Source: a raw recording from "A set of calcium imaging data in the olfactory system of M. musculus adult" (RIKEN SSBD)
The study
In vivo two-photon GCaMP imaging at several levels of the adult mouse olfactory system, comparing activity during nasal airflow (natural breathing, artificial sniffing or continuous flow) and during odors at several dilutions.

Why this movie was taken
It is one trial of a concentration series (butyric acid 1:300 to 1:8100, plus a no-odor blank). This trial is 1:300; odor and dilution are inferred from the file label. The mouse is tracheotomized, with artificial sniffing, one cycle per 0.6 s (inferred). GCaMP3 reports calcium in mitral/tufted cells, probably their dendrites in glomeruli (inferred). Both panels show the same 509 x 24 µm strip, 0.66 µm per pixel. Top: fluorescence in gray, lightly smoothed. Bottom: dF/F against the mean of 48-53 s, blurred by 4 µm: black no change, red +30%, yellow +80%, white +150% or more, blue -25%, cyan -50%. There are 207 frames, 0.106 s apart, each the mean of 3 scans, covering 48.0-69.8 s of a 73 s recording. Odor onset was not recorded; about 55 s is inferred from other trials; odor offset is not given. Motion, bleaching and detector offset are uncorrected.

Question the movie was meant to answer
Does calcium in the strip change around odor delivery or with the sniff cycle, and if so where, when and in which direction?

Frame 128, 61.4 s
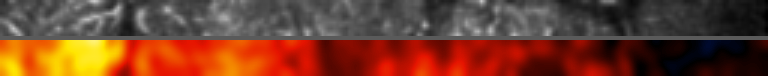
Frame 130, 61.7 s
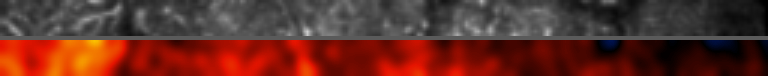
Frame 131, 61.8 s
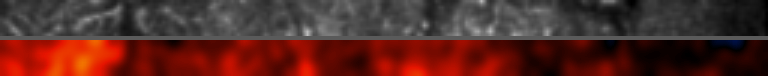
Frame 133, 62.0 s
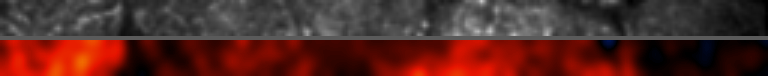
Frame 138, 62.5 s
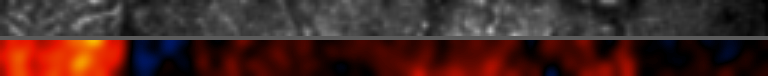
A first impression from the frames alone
The left-end glomerulus pulses at a different sniff phase in its after-odor tail than during odor. From the peak times in the notes, the last clear odor pulse is at 61.1 s and the tail pulses are at 62.7, 63.3, 63.9 s and on. The 1.6 s between them is about 2.7 cycles of 0.6 s, so the peak moves by roughly a third of a cycle (about 0.2 s earlier or 0.4 s later). During odor the left end was nearly opposite to the bright glomerulus (61.1 against 61.4 s). Its first tail peak falls one cycle plus about 0.1 s after the bright glomerulus peak at 62.0 s, close to the 0.1 s lag before odor. Inference: the tail may be ordinary airflow-paced input riding on raised dendritic calcium or excitability, not the odor drive simply persisting. Lingering odor at a lower effective concentration could also shift the phase, because response latency is known to depend on concentration. Falling drive may also have cut the 61.1 s pulse short and made its peak look early. Sampling is only 0.106 s.

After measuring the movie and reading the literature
After odor, one glomerulus reverses its sniff timing
In one glomerulus of one mouse, calcium stays raised for at least 8 seconds after butyric acid stops, and its small pulses with each artificial sniff then come almost half a cycle away from where they came before and during the odor, in 4 of 4 odor trials and 0 of 1 no-odor trials; the cause is untested.

Cause first: it is not tested here. What is seen is a near-reversal of sniff timing in one glomerulus of one mouse, in 4 of 4 odor trials and 0 of 1 blanks.

After butyric acid ends, calcium in the left-end glomerulus does not return to rest. It dips to 1.7-1.8 times baseline, climbs to 2.2-2.35 times, and is still about 1.8 times baseline at the end of the movie. The reader noticed that the sniff pulses in this tail seemed to come at a different time in the cycle. They do. In the main movie they peak 222±11 ms into the 598 ms cycle before odor, 167±3 ms during odor, and 490±16 then 476±10 ms in the two halves of the tail. A neighbouring territory stays at 125, 95, 96 ms, so the pump did not slip. The tail-minus-odor shift is -260 to -269 ms at the four doses, -13 ms in the blank; 24 of 24 two-cycle tail windows in odor trials show it, 0 of 6 in the blank.

Could the processing make it? Averaging three scans gives 0.106 s samples, about 5.6 per cycle, which blurs pulses but treats all windows and territories alike; the neighbour does not move. The excerpt has no repeated frames, and baseline division cannot change phase. Detrending, leak and in-plane motion were checked. Single-plane imaging cannot rule out axial motion.

The interpretation needs changing. The reader suggested ordinary airflow input on raised calcium, partly because the lag to the bright glomerulus resembled the pre-odor lag. But that glomerulus had moved by half a cycle itself. The tail is 262-275 ms from the pre-odor timing, so neither the odor rhythm nor the ordinary airflow rhythm is restored. Nor is this a rule for all glomeruli: the bright one behaves differently from trial to trial, and territories 2 and 3, where measurable, do not reverse.

Weaker lingering odor arriving later fits poorly, since 27-fold dilution does not delay the odor-period pulse. I favour a circuit cause (about 45%, inferred): tonically active dendrites in which each sniff brings net inhibition, as sniff-locked oscillations of either sign are known in these cells (PMC3432043). Against it, the shift falls short of an exact half cycle. The strongest rival (about 25%) is in the nose: retained odor diluted by each pulse of air. These recordings cannot separate the two.

The nearest paper opened, PMC13066794, reports lasting, inverted post-odor activity across mouse glomeruli, without sniff phase in the passages read. Left as new is the reversed sniff timing within one still-active glomerulus. The likely source paper (Iwata et al. 2017) could not be opened and may already show it.

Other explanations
1. Reader's reading, ordinary airflow input on raised calcium (about 5%): predicts the pre-odor phase in the tail. Seen against it: tail is 262-275 ms from pre in 4 of 4. The negative half, 'not the odor drive simply persisting', is supported in phase.
2. Lingering odor with concentration-dependent latency (about 15%): predicts later peaks at weaker doses. Against: in odor, L minus '4' is 72, 51, 48, 40 ms from 1:300 to 1:8100, no delay with dilution. The blank shows a small L rise at 57-61 s (1.23x), possibly trace odor (inferred), in the ordinary phase (+77 ms). Much weaker residue is not excluded.
3. Peripheral inversion (about 25%): odor held in mucus or nose, diluted by each flow pulse, so sensory neurons dip with flow. Predicts antiphase pulses naturally. The dose-independent tail and the dip then rise argue against it only moderately. Needs axon imaging; not testable here.
4. Falling drive cutting the last pulse short: excluded, since the shift holds in 24 of 24 tail windows to the end of the movie.
5. Motion, pump step, leak, saturation, fitting (about 5%): see observation details. Axial motion cannot be measured directly.
6. Unspecified, such as cortical feedback or intrinsic rebound (about 5%).

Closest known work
NEAREST OPENED: PMC13066794 (passages): awake mouse mitral/tufted glomeruli at 15-18 Hz; post-odor activity is persistent and anticorrelated with the odor response. Same: lasting post-odor state in the same compartment. Differs: different glomeruli are ON or OFF, and the passages read contain no sniff-phase analysis. Left as new: one ON glomerulus stays raised while its sniff phase nearly reverses.
PMC3432043 (passages): rat mitral/tufted respiratory membrane oscillations positive or negative, depending on excitability and odor. Same: sign is state-dependent. Differs: no post-odor glomerular reversal in passages read.
PMC7378796 (passages): differing sniff phases of tufted and mitral cells, odor-evoked phase advance. Differs: baseline and odor period, not post-odor.
PMC3578271 (passages): OFF responses in juxtaglomerular cells; spiking keeps its respiratory pattern in odor.
PMC6397952 (passages): responses to concentration decrements, read out as spikes per sniff.
PMC4672005 (passages): latency depends on concentration and adaptation; basis for rival 2.
PMC5719977 (passages): slow adaptation to background odor; no sniff phase in passages read.
Iwata et al. 2017: not accessible.

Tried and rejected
Bright glomerulus B as phase reference: it flips itself. B after odor: phase against '4' is -237, -102, -12, -2 ms from strongest to weakest dose; the post-odor reversal is thus not a rule for glomeruli in general, and dose and trial order are confounded. Territories 2 and 3 in the tail of 1:300 and 1:900: amplitude 0.01-0.02, too weak; where measurable (1:2700, 1:8100) they do not reverse. With territory 2 as reference the pre-to-tail shift is 226-274 ms, with R 260-299 ms in size: smaller in 1:300 with territory 2, where its tail is weak. R during odor: no usable phase. Whole-tail motion in 1:300 looked larger (0.25 px); limiting to 62.4-67.5 s removed it and the phase at 62.4-66 s is the same. The fixed-window dip looked weak in 1:2700 (2.03 to 2.16x); with cycle averaging it is 1.83 to 2.24x, because that odor ended earlier. A last literature search failed at the limit.

